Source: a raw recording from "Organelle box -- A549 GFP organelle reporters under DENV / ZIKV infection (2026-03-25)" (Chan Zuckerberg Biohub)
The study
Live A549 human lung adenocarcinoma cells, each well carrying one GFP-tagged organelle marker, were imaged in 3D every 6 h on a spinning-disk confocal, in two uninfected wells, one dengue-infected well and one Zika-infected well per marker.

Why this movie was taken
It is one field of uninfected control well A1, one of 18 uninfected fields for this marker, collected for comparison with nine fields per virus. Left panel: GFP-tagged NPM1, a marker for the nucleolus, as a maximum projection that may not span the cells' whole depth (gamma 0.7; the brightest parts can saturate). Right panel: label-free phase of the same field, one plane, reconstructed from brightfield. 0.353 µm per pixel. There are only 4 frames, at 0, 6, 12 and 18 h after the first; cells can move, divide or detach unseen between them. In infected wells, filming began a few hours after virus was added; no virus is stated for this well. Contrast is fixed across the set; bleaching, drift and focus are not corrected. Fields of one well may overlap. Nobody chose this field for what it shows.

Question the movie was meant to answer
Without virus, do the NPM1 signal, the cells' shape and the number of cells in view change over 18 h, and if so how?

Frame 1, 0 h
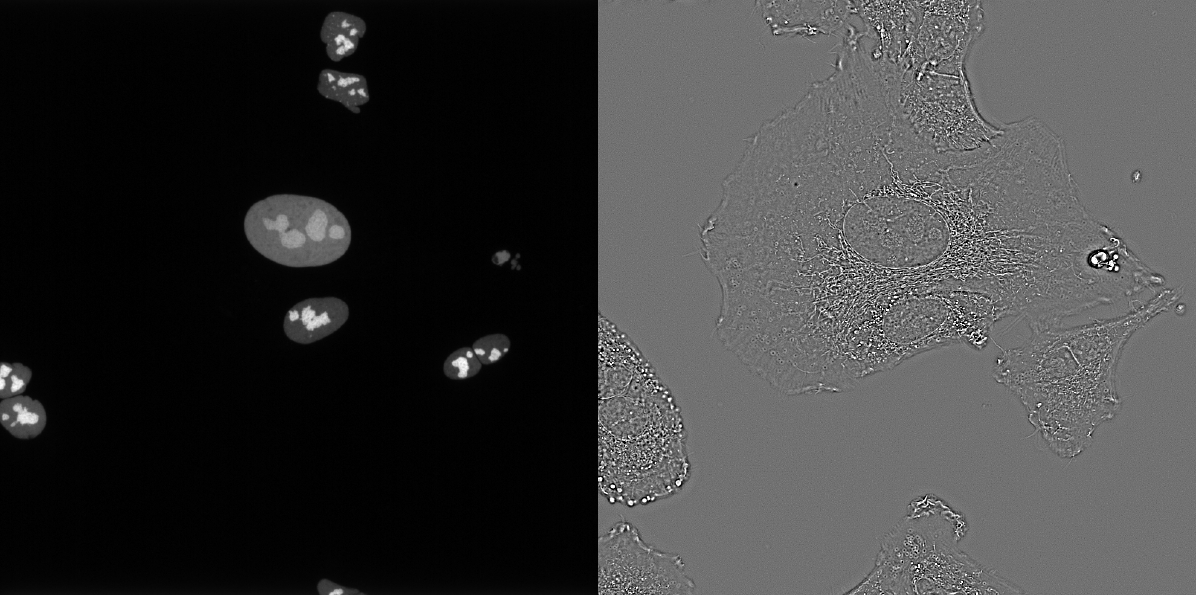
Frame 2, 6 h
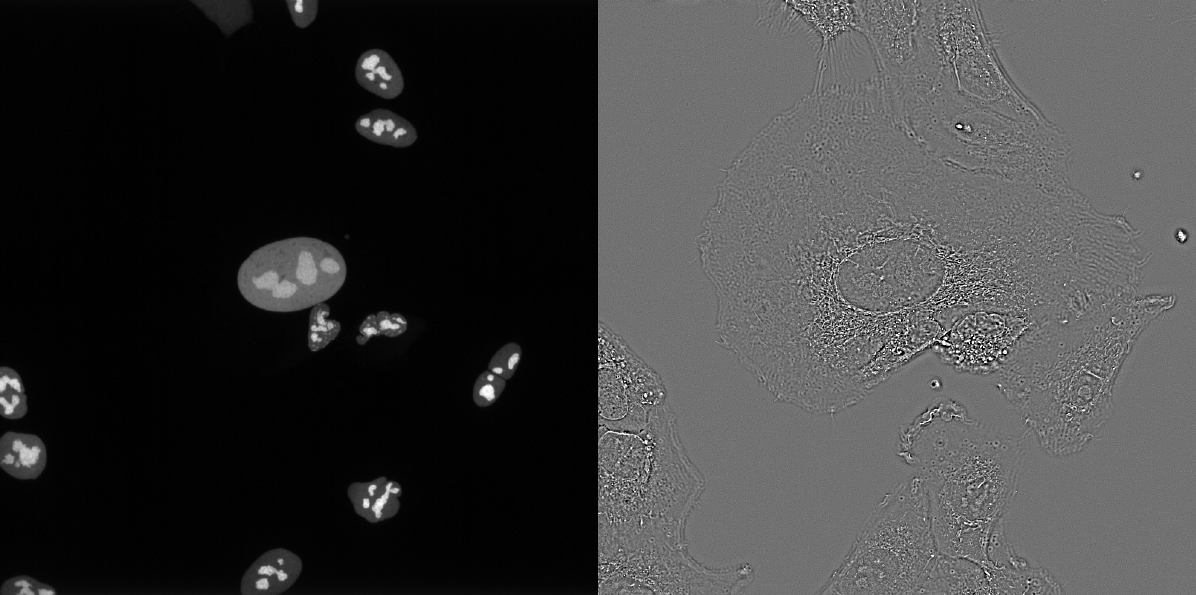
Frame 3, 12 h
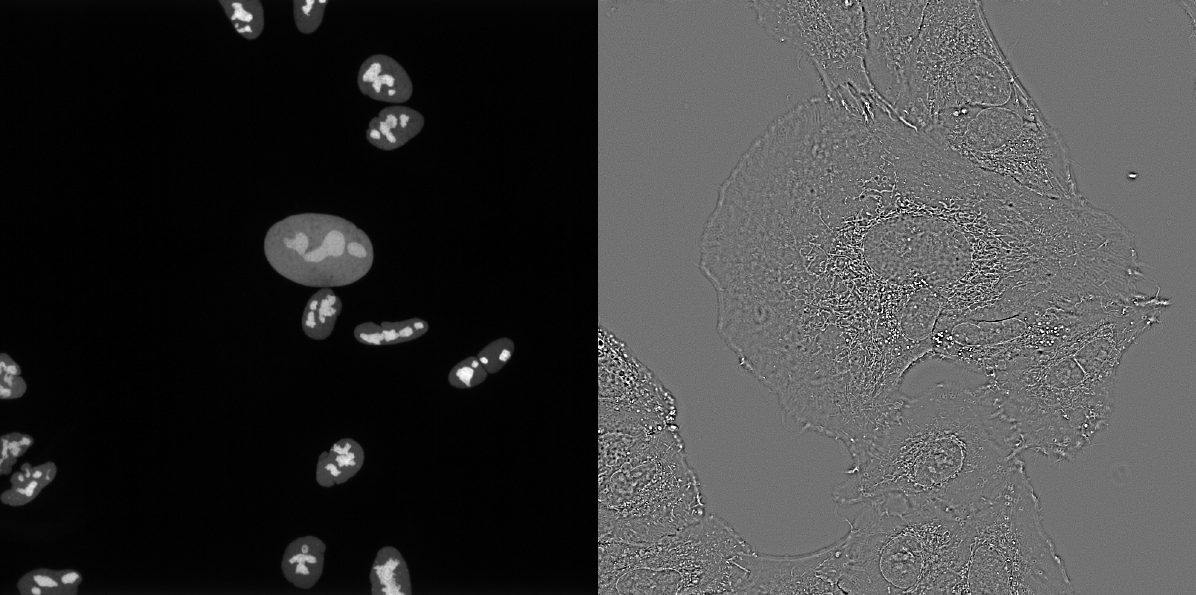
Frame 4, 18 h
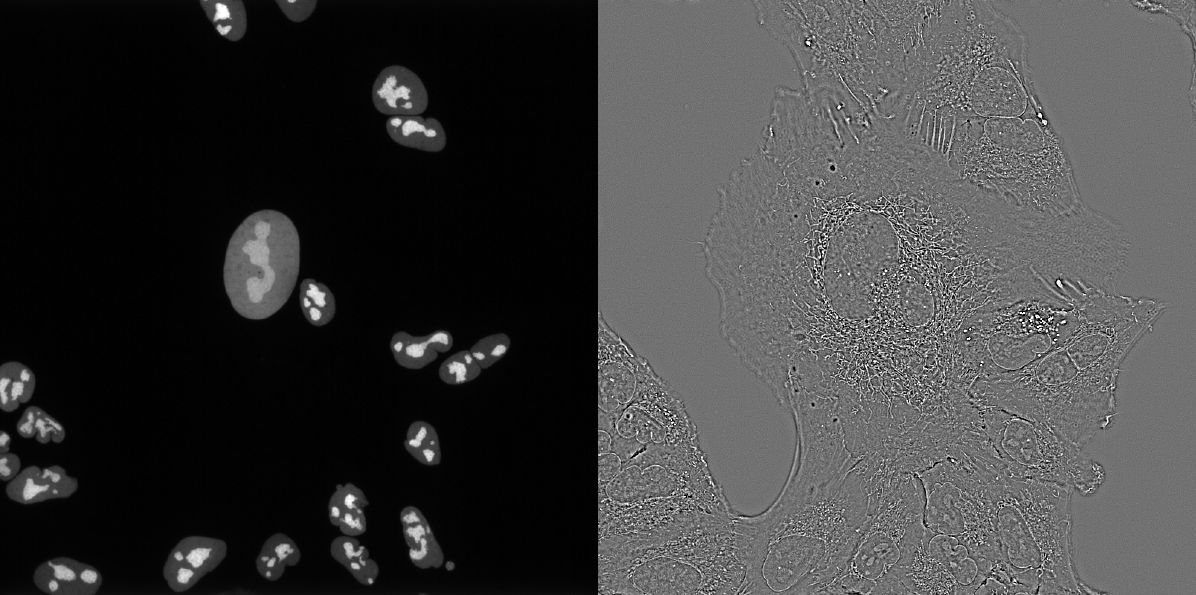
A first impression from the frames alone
A giant nucleus holds NPM1 in a stable, weakly partitioned state for 18 h. Seen: the giant nucleus keeps bright nucleoplasmic NPM1 and smooth nucleoli that are dimmer than its neighbours' nucleoli. Nucleolar signal is only about twice nucleoplasmic, against about sixfold elsewhere, and this holds in all four frames. Known: NPM1 partitioning depends on rRNA, ribosomal proteins and NPM1 modification. Inference: excess NPM1 spilling over should leave nucleoli at least as bright as the neighbours', so overexpression alone fits poorly. Reduced rRNA supply, altered phosphorylation or oligomerisation, or a polyploid or senescent nucleus are alternatives. The persistence suggests a cell state and argues against a passing stress or prophase.

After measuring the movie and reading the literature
A minority of cells under-concentrates NPM1 in nucleoli
The giant nucleus really does hold its tagged NPM1 only about twice as strongly in nucleoli as around them for 18 h, but so does a separate minority of mostly ordinary-sized nuclei in all six fields, so giant size is not required; the cause is untested, and a variant of the tagged protein in part of the cell line is the likeliest.

What cannot be tested comes first: no 3D slices, tag sequence, total NPM1 or second nucleolar marker are available, so the mechanism below is inference.

The giant nucleus is as described. Its NPM1 signal is 1.9-2.0 times higher in nucleoli than in nucleoplasm in 4 of 4 frames, against a median of 5.5 in the normal class, with about twice the usual nucleoplasmic and 0.7 times the usual nucleolar signal.

It is not alone. Low nuclei occur in 6 of 6 fields: 88 of 456 nucleus-frames have a ratio below 3, and the distribution has two modes, near 1.9 and 5.3, with few in between. The modes appear at every time point and survive black-point offsets. Low and normal nuclei of similar size lie side by side, so projection cannot explain the class, although it could distort any one ratio. The giant's smooth nucleoli match the low class.

Size is not required, since the median low nucleus is 193 um2. But it may matter: among well-outlined nuclei over 350 um2, 12 of 17 nucleus-frames are low, against 64 of 296 smaller ones. These come from very few nuclei, and no normal nucleus as large as the giant was found, so a contribution of giantness stays open.

The state lasts. About 20 automatic links, some following the same nucleus, stayed low over 6 h, as did the giant over 18 h; the one normal-to-low switch among 123 links was a mislink. Inheritance rests on one likely division, not filmed, whose two daughters are low; 0 of 22 sister-like pair observations are mixed, but only this pair is low. Low nuclei cluster at three of four time points in all fields (p 0.01 or less; first time point p=0.06), as small clones would, though local conditions could do the same.

Mean signal is similar in both classes, so simple excess fits poorly, as the first reader argued. My best explanation, at about 55%, is that part of the line carries a GFP-NPM1 variant that binds nucleoli weakly. NPM1 without its oligomerisation domain is diffuse in null fibroblasts, and knock-in tagging can be imprecise, but the record does not say how this line was made. A lasting difference in NPM1 modification or nucleolar chemistry remains at about 25%; phosphorylated NPM1 is nucleoplasmic.

The first reader was right about persistence and wrong that the giant is special. In the dengue field 27 of 70 nucleus-frames are low, and 6 of 11 nuclei were already low at its first frame; pooled NPM1 measures should be split by class before viral effects are claimed.

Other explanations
1. Lasting difference in endogenous NPM1 modification, oligomerisation or rRNA supply, about 25%. For: same persistence and clustering; published modified NPM1 is nucleoplasmic. Against: needs a near two-state distribution; low nuclei have normal nucleolar area fraction (22% vs 21%). Not excluded.
2. State tied to very large, polyploid or senescent nuclei, about 10%. For: 12 of 17 nucleus-frames over 350 um2 are low, though from very few nuclei; no high nucleus of giant size exists to compare. Against: most low nuclei are ordinary (median 193 um2), one seems to have divided, and large high nuclei exist. It could be why the giant is low, not why the class exists.
3. Overexpression with saturation, about 4%. Against: low-class nucleoli are dimmer (389 vs 679) and mean signal is not higher (224 vs 229).
4. Projection, focus, gamma or segmentation, about 3%. A maximum projection can miss depth and exaggerate or reduce ratios, and could contribute to the giant's value. Against it as the cause: low and normal nuclei of like size lie side by side, and two modes survive linearisation and offsets.
5. Prophase/early G1 or passing stress, about 3%. Some single low frames look near-mitotic (frame 1), but about 20 links and the giant stay low.

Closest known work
Nearest: PMC4786410 (opened). In Npm1-null fibroblasts mCherry-NPM1 without the oligomerisation domain is diffuse through the nucleus; others saw C-terminally truncated NPM1 still in nucleoli when wild-type was present. Same: tagged NPM1 with lost nucleolar enrichment. Left as new here: a spontaneous, two-mode, persistent minority in an A549 reporter line, measured over 18 h.
PMC13663732 (opened): Tyr17/29/67-phosphorylated NPM1 is mainly nucleoplasmic; UVC shifts NPM1. Differs: damage response, not a persistent minority.
PMC5838202 (opened): nucleoplasmic and nucleolar NPM1 oligomer pools, NPM1.3 isoform, oligomerisation-dead mutant. Differs: biochemistry.
PMC12075812 (opened): knock-in tagging yields partial and asymmetric integration. Differs: HNRNPA1/RAB11A, and most positive cells localise as expected, which does not favour my reading.
PMC5133708 (abstract only): stress-driven release of NPM1.

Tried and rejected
Size as sole cause: no overall trend, but the large tail is enriched in low nuclei, so a contribution is kept. Saturation/gamma/black point: two modes survive. Class switching: 1 of 123 high links, rejected as a mislink; 1 intermediate-to-high link kept. Phase contrast of nucleoli: 3.6 vs 4.3, p=0.09; edge sharpness, nuclear solidity and internal variation do differ between classes, partly because contrast is lower. Infection effect: not testable from one field per virus; 6 of 11 DENV nuclei were already low in its first frame. A diffuse mitotic cell was not used, its class being unknown. The small normal nucleus beside the giant looks like a separate overlapping cell in phase, unproven; if it shared the giant's cytoplasm, the variant-protein reading would be in trouble. The first reader's own refutation test (summed 3D slices) cannot be run.

